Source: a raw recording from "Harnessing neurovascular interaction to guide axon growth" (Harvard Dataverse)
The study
The authors grow microvessels from human brain endothelial cells (hCMEC/D3, unlabelled) and GFP-labelled human brain vascular pericytes in a collagen/hyaluronan hydrogel inside a microfluidic device, as part of work on spinal cord repair. No neurons or axons are described in this assay.

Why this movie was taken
It is one of many stage positions recorded for a barrier assay. 4-kDa FITC-dextran is perfused through the gel, outside the vessels, with thrombin (10 U/mL) in some other recordings. Here the file name indicates culture without flow and names no thrombin; day 5 and the cell and dye identities are inferred from the paper. Live, single confocal plane; grey is 488 nm fluorescence, with GFP (bright cells) and dextran (diffuse signal) sharing one channel. Anything that excludes dye would look dark; not every field need contain a lumen. 59 frames, 61.1 s apart, 0 to 59.0 min; time 0 is frame 1, and perfusion onset and pump rate are unrecorded. 0.82 µm/pixel, 768 px wide (about 630 µm). Smoothed and downsized, fixed contrast, gamma 0.7; not registered, so gel or focus drift can shift cells or take them out of the plane. Horizontal seams would be imaging artefacts.

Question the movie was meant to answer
How does dextran signal change over time in the gel and in any vessel lumens in this plane, without thrombin?

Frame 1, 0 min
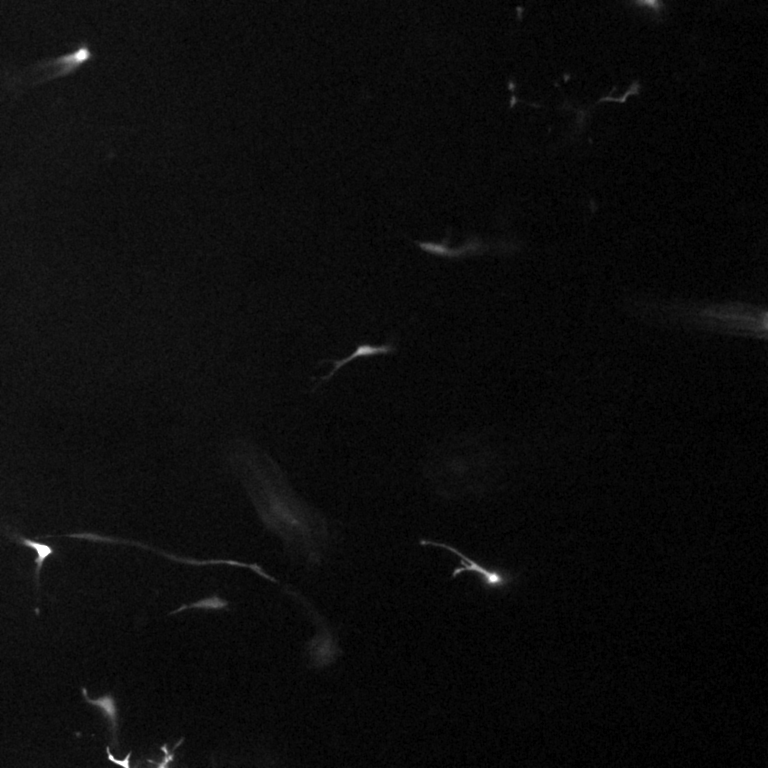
The system is a model of the brain's small vessels: endothelial cells that can form tubes, and pericytes that support them, embedded in a collagen/hyaluronan gel. In brain capillaries, endothelial tight junctions and low transcytosis restrict leakage, and pericytes help maintain that barrier. Here, a 4-kDa dextran small enough to move readily through the gel's pores is supplied outside the vessels, so a sealed lumen should stay darker than the gel while a leaky one fills. Without thrombin, which in other endothelia drives RhoA-dependent contraction and opens junctions, this recording reports baseline behaviour.

At present little dextran has reached the gel, which is almost dark but already brightens several-fold from right to left, so the first dye has probably begun to arrive. The signal comes mainly from GFP pericytes, sparse and mostly separate, with compact bodies and branched processes that probably grip matrix fibres. One process runs roughly 240 µm from near a bright pericyte toward a blurred body that may be its own soma. Broad, faint, striated forms are probably pericytes spread above or below the plane, possibly along vessels. The endothelium is unlabelled, so without surrounding dye a lumen could not be recognised; neither its presence nor its barrier can be judged yet.

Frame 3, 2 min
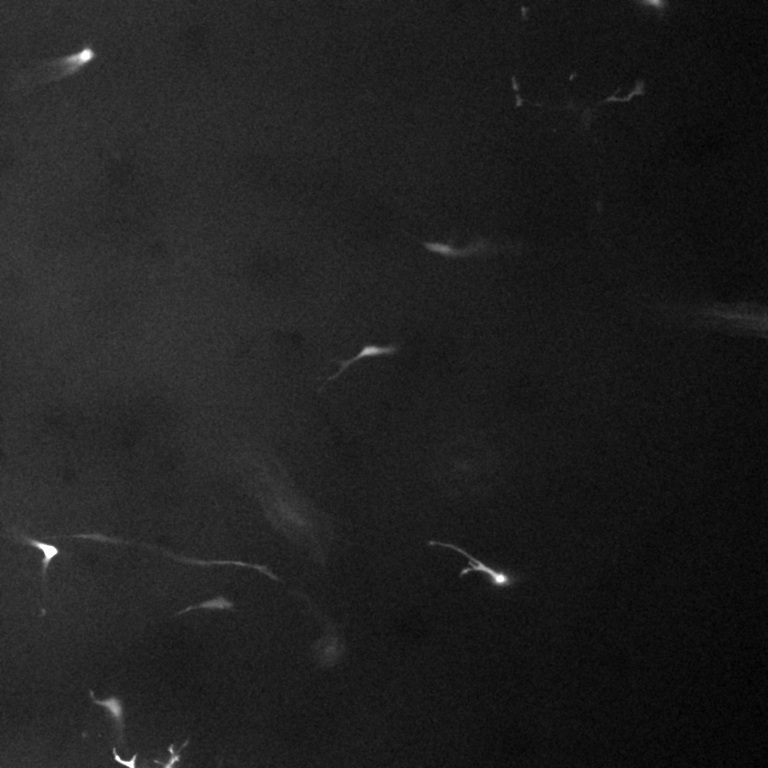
Dextran is now entering the gel from the left: the matrix there brightens within 1 min and more strongly by 2 min, while the far right lags. This confirms the slight left-side brightness at the start as the probable leading edge of the dye. A 4-kDa dextran diffusing at roughly 100 µm²/s would spread 150-200 µm in 2 min, so diffusion could explain much of this broad gradient, with perfusion-driven flow through the pores possibly adding to it.

As the gel fills, faint dark patches emerge on the dye-rich side, mostly between the pericytes. They are probably dye-excluding volumes, such as unlabelled endothelial cells or blurred parts of vessels, but none yet shows a continuous wall or tube, so barrier function remains untested.

The pericytes keep their shapes and shift together about 5 µm away from the dye-rich side, suggesting gel or stage movement rather than migration; their fading fine processes probably reflect focus change, not retraction.

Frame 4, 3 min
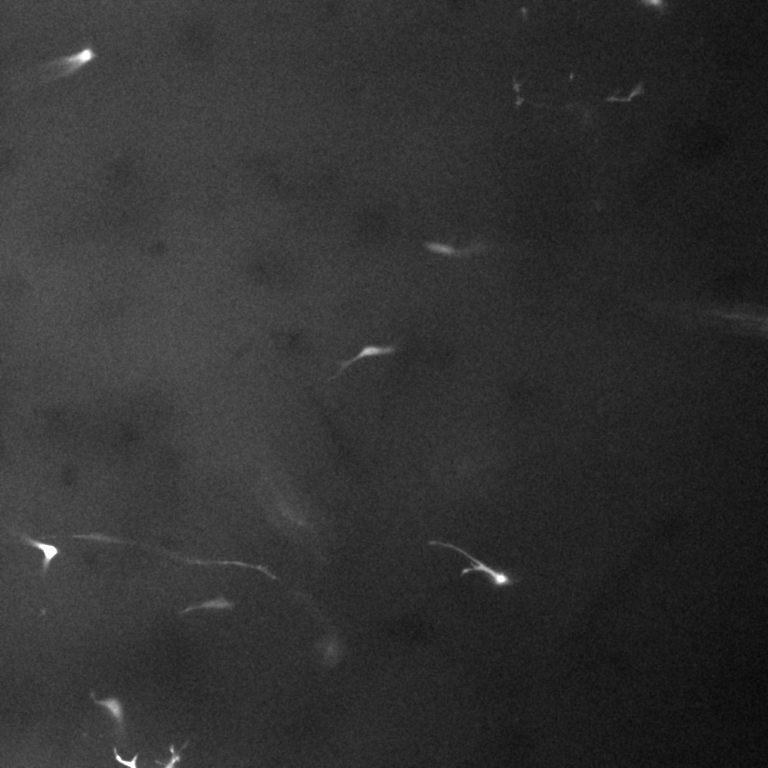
Dextran keeps loading the gel: the dye-rich left half brightens markedly within a minute, and the rise now extends past the central pericytes, with the far right still lagging. Diffusion alone would give a spread of about 200 µm by now, so a clear rise beyond 400 µm from the left edge suggests help from flow through the pores, dye arriving from above or below the plane, or both.

The brighter matrix makes the dye-excluding patches clearer. They keep their positions, supporting real cell-sized or larger volumes rather than uneven dye, and new ones appear farther right as dye arrives. A faint dark streak, roughly 70 µm long, now runs below the central pericyte. It could be an elongated endothelial cell or a thin, out-of-focus vessel, but no wall or lumen is resolved, so its darkness cannot yet be read as barrier function.

The pericytes stay in place. Some fine processes fade while the blurred form at the right edge sharpens, which favours focus drift, though rising dye background also hides faint processes.

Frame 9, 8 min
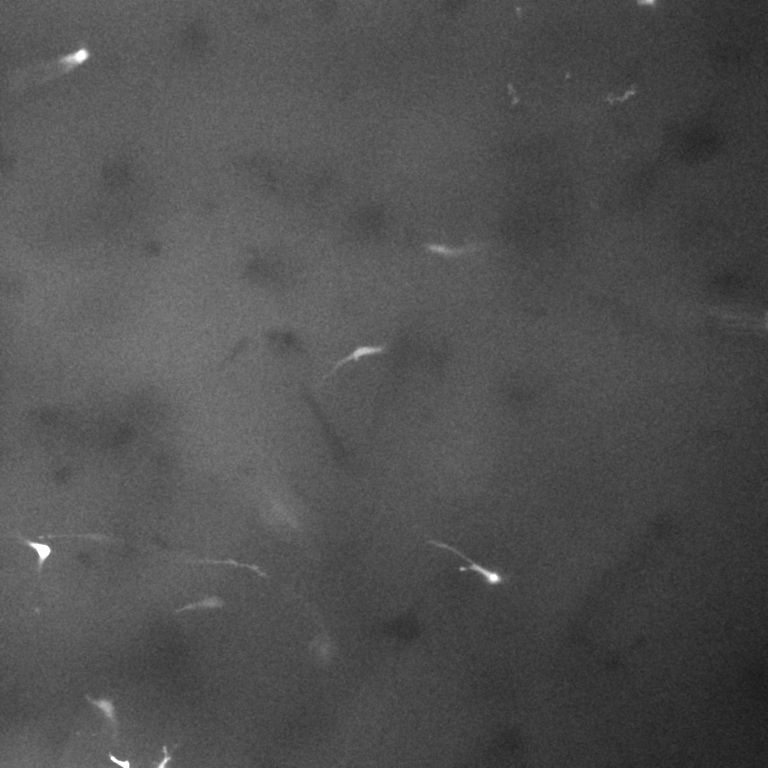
Dextran now permeates the whole gel plane. The right side, nearly dark at 3 min, brightens steadily, while the dye-rich left gains more slowly in the later minutes, so the gradient flattens without vanishing. This fits the left side approaching its source concentration while dye spreads onward by diffusion, probably with some flow.

The dye now reveals excluding volumes across the field, including new ones on the right. The streak below the central pericyte is clearer, about 70 µm long and 10-15 µm wide. A vaguer diagonal band appears at lower right. Both could be elongated endothelial cells or narrow vessels. The streak brightens with the gel yet stays darker, consistent with exclusion under out-of-focus dye haze, but slow entry cannot be ruled out without a resolved lumen.

Pericyte bodies keep their form and shift together about 5 µm back toward the dye-rich side, mostly between 3 and 5 min, which returns them to their starting positions and argues against a steady push by incoming fluid. Fine processes fade further, probably from focus drift and rising background.

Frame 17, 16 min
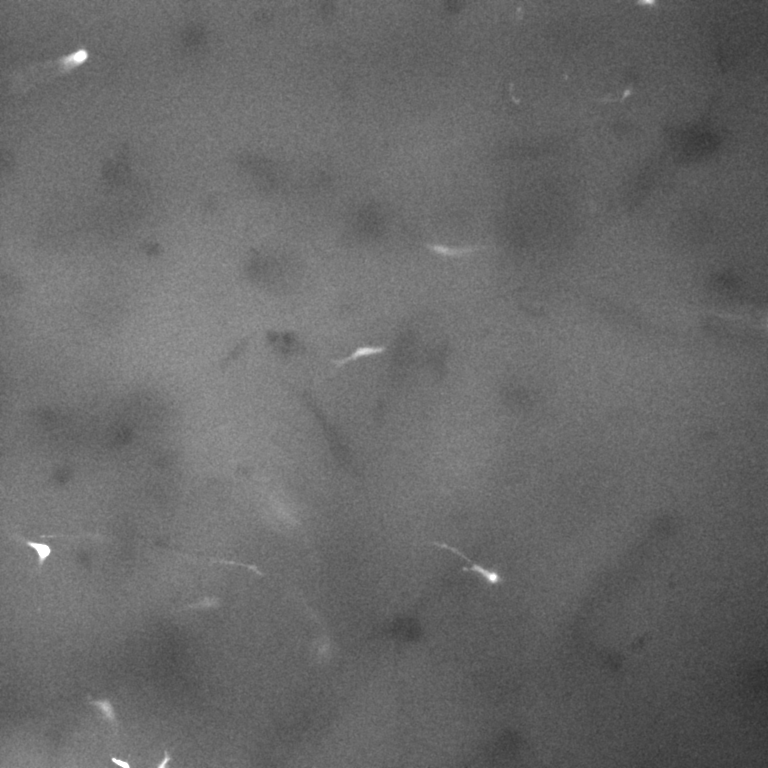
Dextran is still loading the gel and evening out across it. The right side gains proportionally most, rising steadily from minute to minute, while the left brightens more slowly. A shallow gradient remains, as expected when dye near its source approaches a plateau and spreads into the rest of the matrix.

The fuller dye bath reveals longer excluding structures. The diagonal band at lower right is now distinct, roughly 130 µm long and 25-30 µm wide, large for a single cell and so possibly a blurred vessel or endothelial cord. Another faint band leads toward the pericyte at the right edge and runs beside its striated process, an arrangement that would fit a pericyte lying along a vessel. Both brighten with the gel yet stay darker, so exclusion persists, but haze from dye outside the plane prevents measuring leakage without a resolved wall.

Pericyte bodies hold position; thin processes dim or look shorter as the narrow streak blurs, favouring focus drift over retraction.

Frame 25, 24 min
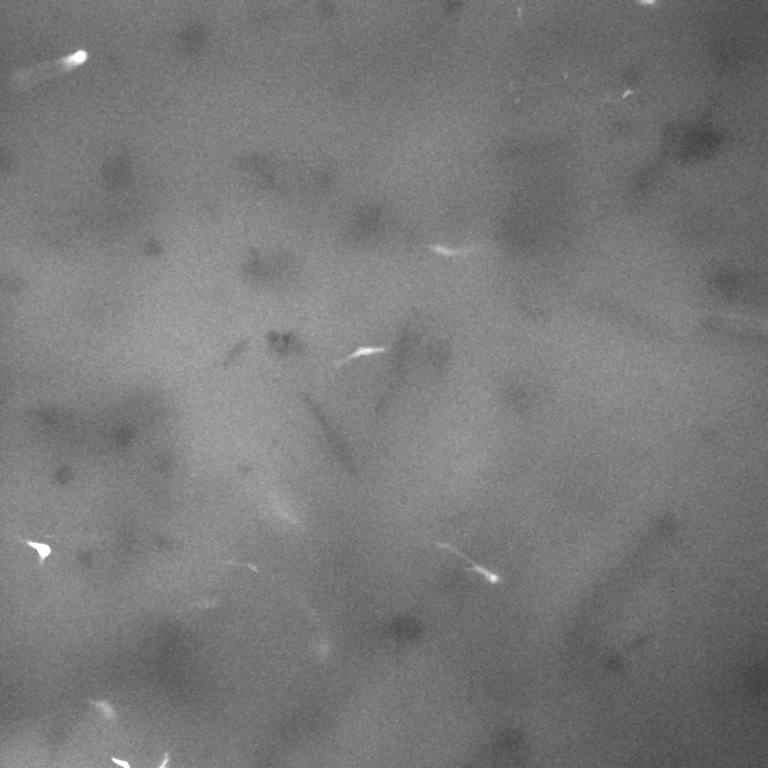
Dextran loading is slowing as the gel nears a more even concentration. The matrix still brightens gradually, and the right side is catching up, though its margin remains dimmer. At the roughly 100 µm²/s assumed earlier, diffusion across this 630-µm field takes about half an hour, so the late flattening fits diffusion without needing strong continuing flow.

The excluding volumes persist with no obvious filling. The dark patch left of the central pericyte now resolves into two or three rounded bodies, probably clustered unlabelled cells, and a thin dark branch beside that pericyte becomes clearer. The lower-right band keeps its course and contrast. A small dye entering freely should erode these contrasts, so the interiors probably still exclude it, but solid endothelial cells would look the same as sealed lumens.

Pericyte bodies stay put. Some fine processes fade while the upper-left pericyte's broad process and the dark narrow streak sharpen, again indicating focus drift rather than remodelling.

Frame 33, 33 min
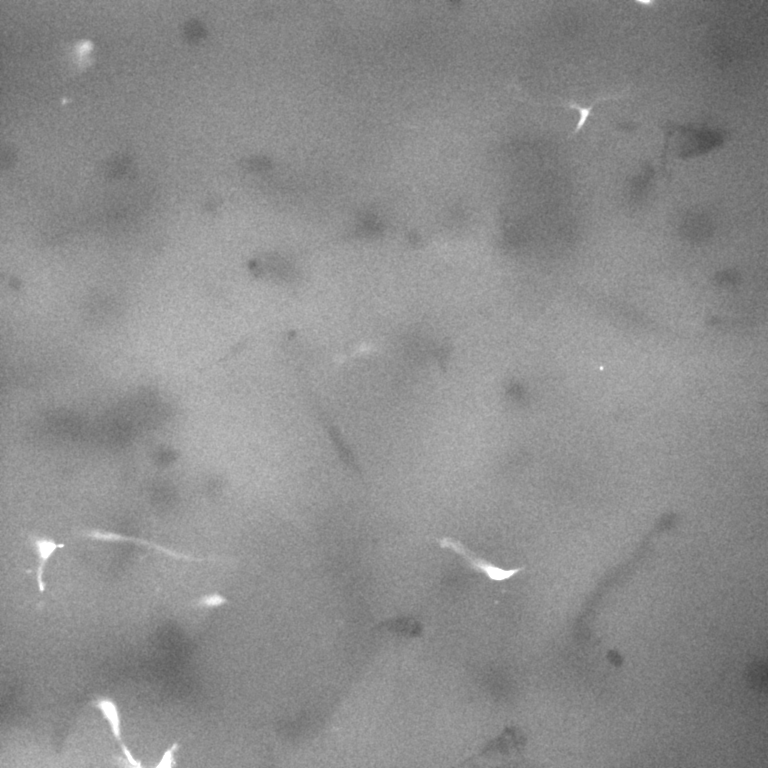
The gel is still loading with dextran. Signal climbs steadily before and after an abrupt jump of the optical plane between 26 and 29 min. The roughly 11% step across that jump cannot be read as dye uptake alone, but from 28 to 33 min the matrix gains another 7%, close to its pace before the jump. The right margin stays dimmer.

The pericytes have not grown or died. Within a minute or two the upper-right cell's arms sharpen again and its body comes into focus, and a process over 100 µm long reappears beside the left pericyte, while the central cells blur or vanish. That is too fast and too coordinated for protrusion. The arms and the long process match those seen at the start, supporting focus loss rather than retraction as the reason they had faded.

The new plane sharpens the lower-right excluding band to roughly 130 µm long and about 16 µm wide, so my earlier 25-30 µm included blur. It tapers and curves like a thin endothelial cord, narrow vessel or elongated cell. It stays darker than the gel through 33 min, showing continued exclusion, but no wall separates sealed lumen from solid cell.

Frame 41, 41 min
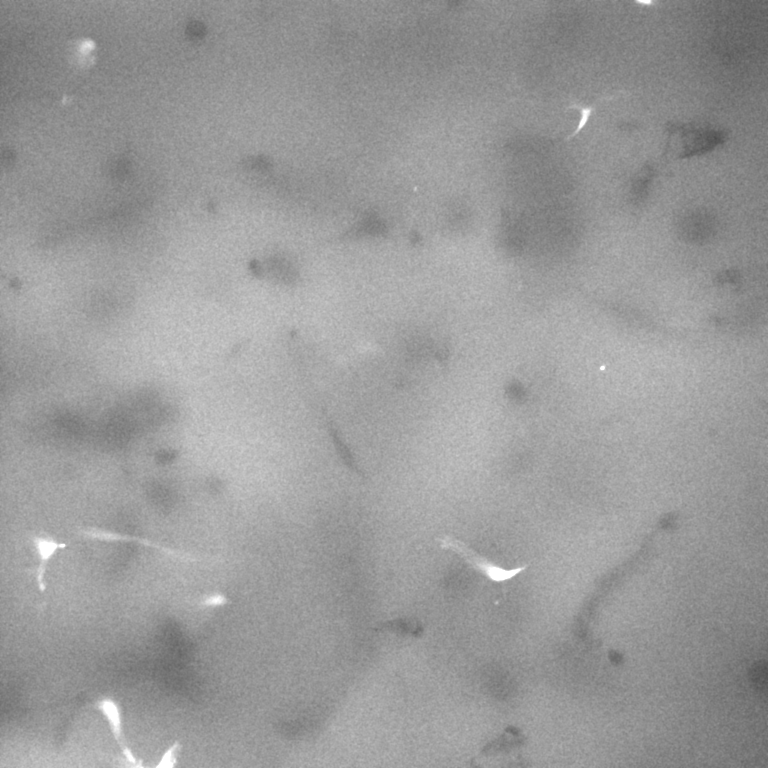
Dextran is still entering the gel. The matrix brightens by about 14% over these 8 min and the right margin by about 18%, so the field keeps loading and evening out at a pace not much slower than before; this is not yet a steady state.

The excluding structures still do not fill. The lower-right band keeps its course and its length of about 130 µm, and it brightens in step with the gel while remaining about 15% darker. This persistence is informative: hCMEC/D3 monolayers pass 4-kDa dextran at about 3 × 10⁻⁶ cm/s (PMC3985548), at which a closed tube about 15 µm wide would equilibrate with a time constant near 2 min. Over 30 min of contrast therefore favours a solid cord or elongated cell over a closed tube of ordinary leakiness. An unusually tight lumen, or a leaky one draining into dye-free medium, remains possible because no wall is resolved.

Pericyte bodies stay anchored. The long left process dims, and the upper-right cell's side arm fades while its lower process looks longer. Slow focus drift probably explains these mixed changes, although small process movements in that cell cannot be excluded.

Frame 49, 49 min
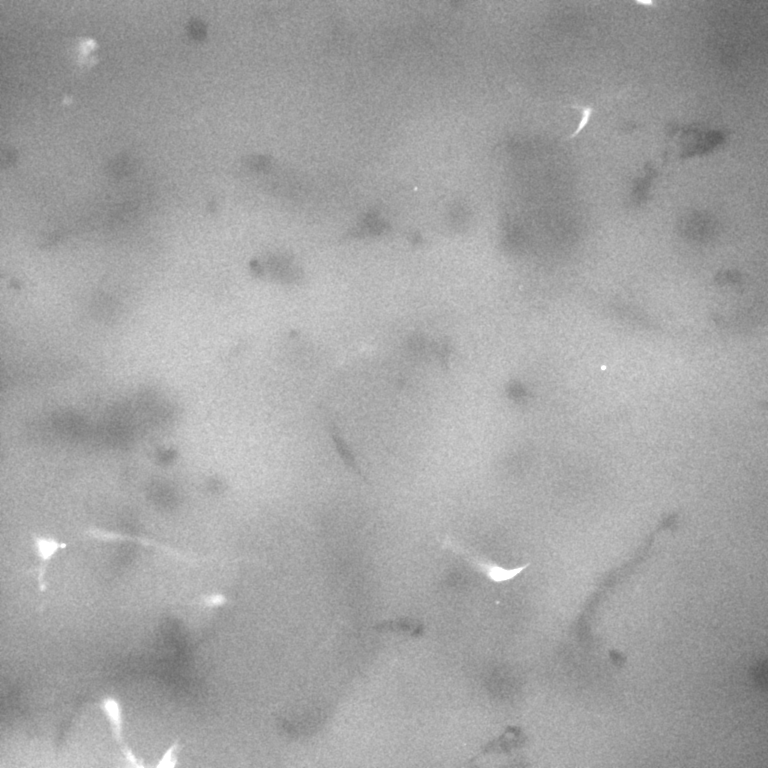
Dextran loading continues but slows. The gel brightens by about 8% over these 8 min, against about 14% in the 8 min before. The right margin gains slightly more, about 11%, so its dimness is at least partly unfinished dye entry, though uneven illumination or depth may add to it.

The lower-right excluding structure keeps its contrast and now looks slightly slimmer and crisper, about 130 µm long and 14-16 µm wide, with a small swelling at its upper end. That swelling could be a cell body or nucleus in a thin endothelial cord, though this is a guess. As the bath around it grows stronger the structure shows no relative filling, which again fits a solid cord, a tight lumen or one that drains.

Pericyte bodies and a tiny bright particle barely move, so the matrix is stable. The central pericyte's rear process and the upper-right cell's side arm dim gradually as the excluding structure sharpens, favouring slow focus drift over retraction.

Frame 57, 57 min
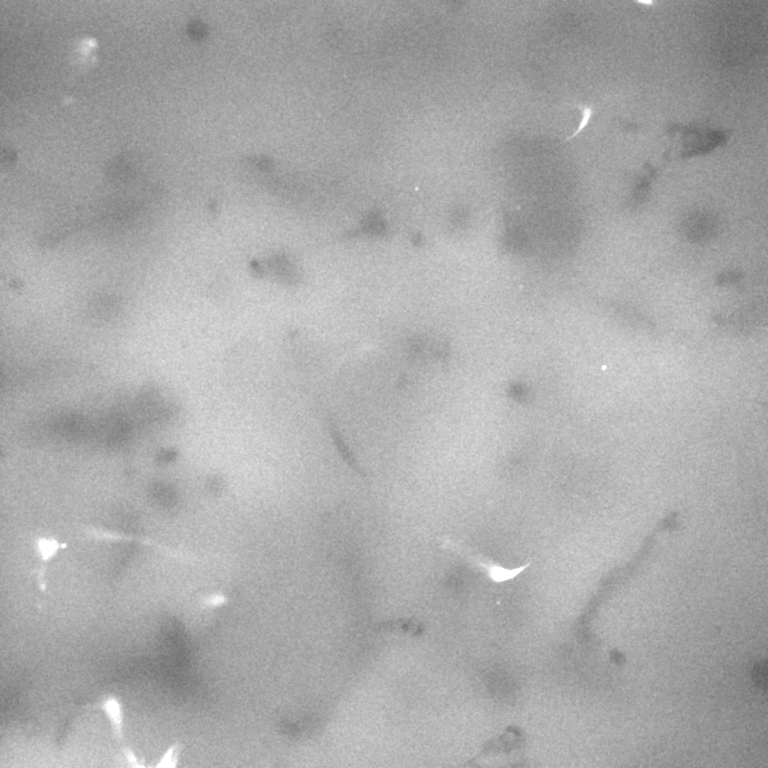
Dextran loading has slowed but not stopped. The gel brightens by about 6% over these 8 min in small, steady steps, and the right margin gains about 8%, so supply still exceeds loss and the bath is approaching a plateau without having reached one. The lower-right excluding structure keeps its course, width and contrast, with no filling along its length.

A broader dark region below the upper-right pericyte, roughly 65 by 100 µm, also persists at about four-fifths of the signal beside it. Mobile dextran would refill a bleached patch that size within a minute or so, so the region is probably an excluding object partly out of focus, such as a cell cluster or wide vessel segment. The pericyte's lower tip reaches the region's upper edge in this view, as a pericyte touching a vessel would, although depth is unknown. Without a visible wall, the region cannot be called a sealed lumen.

Pericyte bodies stay anchored, with no general contraction. The upper-right cell's side arm fades while its lower tip keeps its place, and the long left process fades further. Slow focus drift remains the simplest cause. Overall, the field records gel loading and continued exclusion, but not vessel permeability.

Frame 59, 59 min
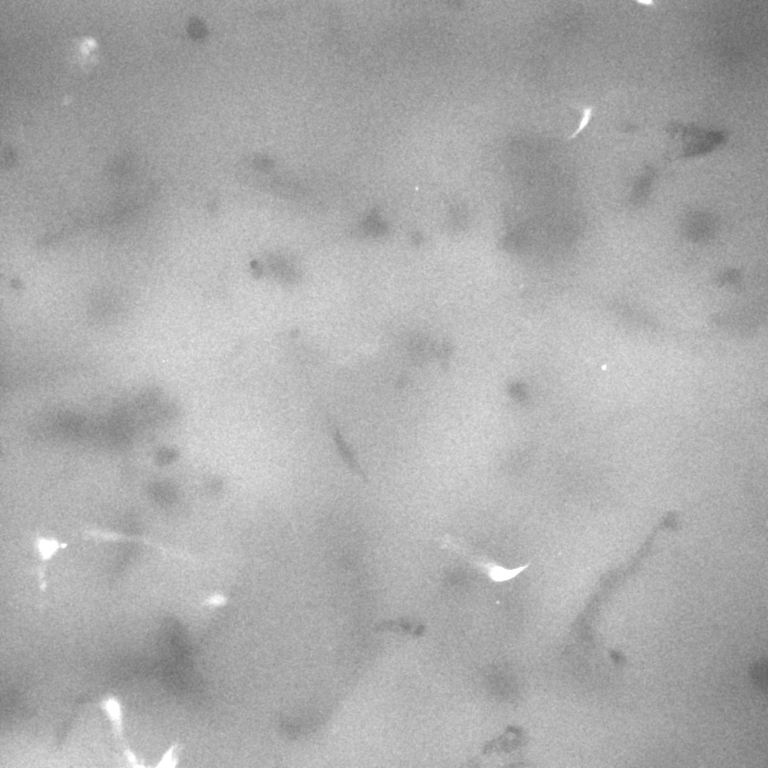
Dextran still creeps upward in the gel: over these last 2 min the signal rises by just under 2%, continuing the slow climb of the previous minutes, and no excluding structure fills. The lower-right cord or vessel keeps its course, width and contrast, and the excluding cells at upper right look the same, so nothing suggests dye entry or cell movement in this short interval.

Pericyte bodies stay anchored, and the upper-right cell's lower tip holds its position.

Without thrombin, then, this hour shows dextran loading a cell-populated gel, fast at first and then progressively more slowly without reaching a true plateau, while cells or vessels continue to exclude it. With no resolved wall or identifiable lumen, that exclusion does not show an intact endothelial barrier, and this field gives no permeability value.

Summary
This brain-microvessel model puts unlabelled endothelial cells and GFP pericytes in a collagen/hyaluronan gel, with 4-kDa dextran supplied outside any vessels. At 0 min the gel holds little dye, already graded from the left. Dextran brightens the left clearly by 1-2 min, permeates the whole plane by 8 min, and spreads rightward more slowly through 24 min. Diffusion, possibly helped early by flow or by dye arriving from other depths, could explain this. A focal jump at about 26-29 min changes which cells are in view and confounds the brightness step there. Loading then continues: the gel gains about a third more signal from 33 to 59 min, at a falling rate, without reaching a plateau.

As dye fills the matrix, unlabelled cells, cords or vessels emerge because they exclude it. None visibly fills. Pericyte bodies stay anchored, with no general contraction; most apparent changes in their processes follow focus. The long-lived exclusion fits solid cells or cords, sealed lumens, or lumens cleared by drainage, which this plane cannot separate.

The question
The movie answers partly. For the gel, the answer is clear in direction: without thrombin, dextran signal reaches about a third of its final level by 8 min and 60% by 24 min, then keeps rising through 59 min, by about 14% from 33 to 41 min, 8% to 49 min and 6% to 57 min. Two other static fields without thrombin also still brighten at the end. The exact curve is uncertain because the focal jump interrupts it and GFP and out-of-focus dye share the channel.

For vessel lumens, it does not answer. The lower-right structure stays about 15% darker than the gel from 33 to 59 min, but no convincing endothelial wall encloses an identifiable lumen. Persistent darkness is therefore not proof of a barrier, and this field gives neither a permeability value nor a thrombin comparison.

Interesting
1. A pericyte process runs about 240 µm at 0 min toward a second, blurred body, and part of it returns after the focal jump. It could be one very elongated cell or a bridge between two; thin tubes link pericytes in mouse retina (PMC8851476). The process is certain, a bridge very uncertain. Z-stacks with two-colour mosaic labelling and photobleaching would test continuity.

2. Most in-focus pericytes lie apart from the excluding structures; exceptions are a process beside a faint band at the right edge and the upper-right cell, whose tip meets a broad dark region. Recruitment may be incomplete. In microwell fibrin cultures about 70% of pericytes join endothelial tubes within 48 h (PMC3877341), so lack of perfusion alone may not explain it. Confidence is low, since contacts could lie out of plane. CD31 staining and 3D distance measurements, with and without flow, would test it.

3. Near the bottom, from about 36 min, a small excluding body has a dark rim and paler centre. It might be an endothelial cell with a vacuole or early lumen, a dying cell, or a cluster with a gap. Confidence is very low. Z-stacks with podocalyxin, CD31 and a viability dye would discriminate.

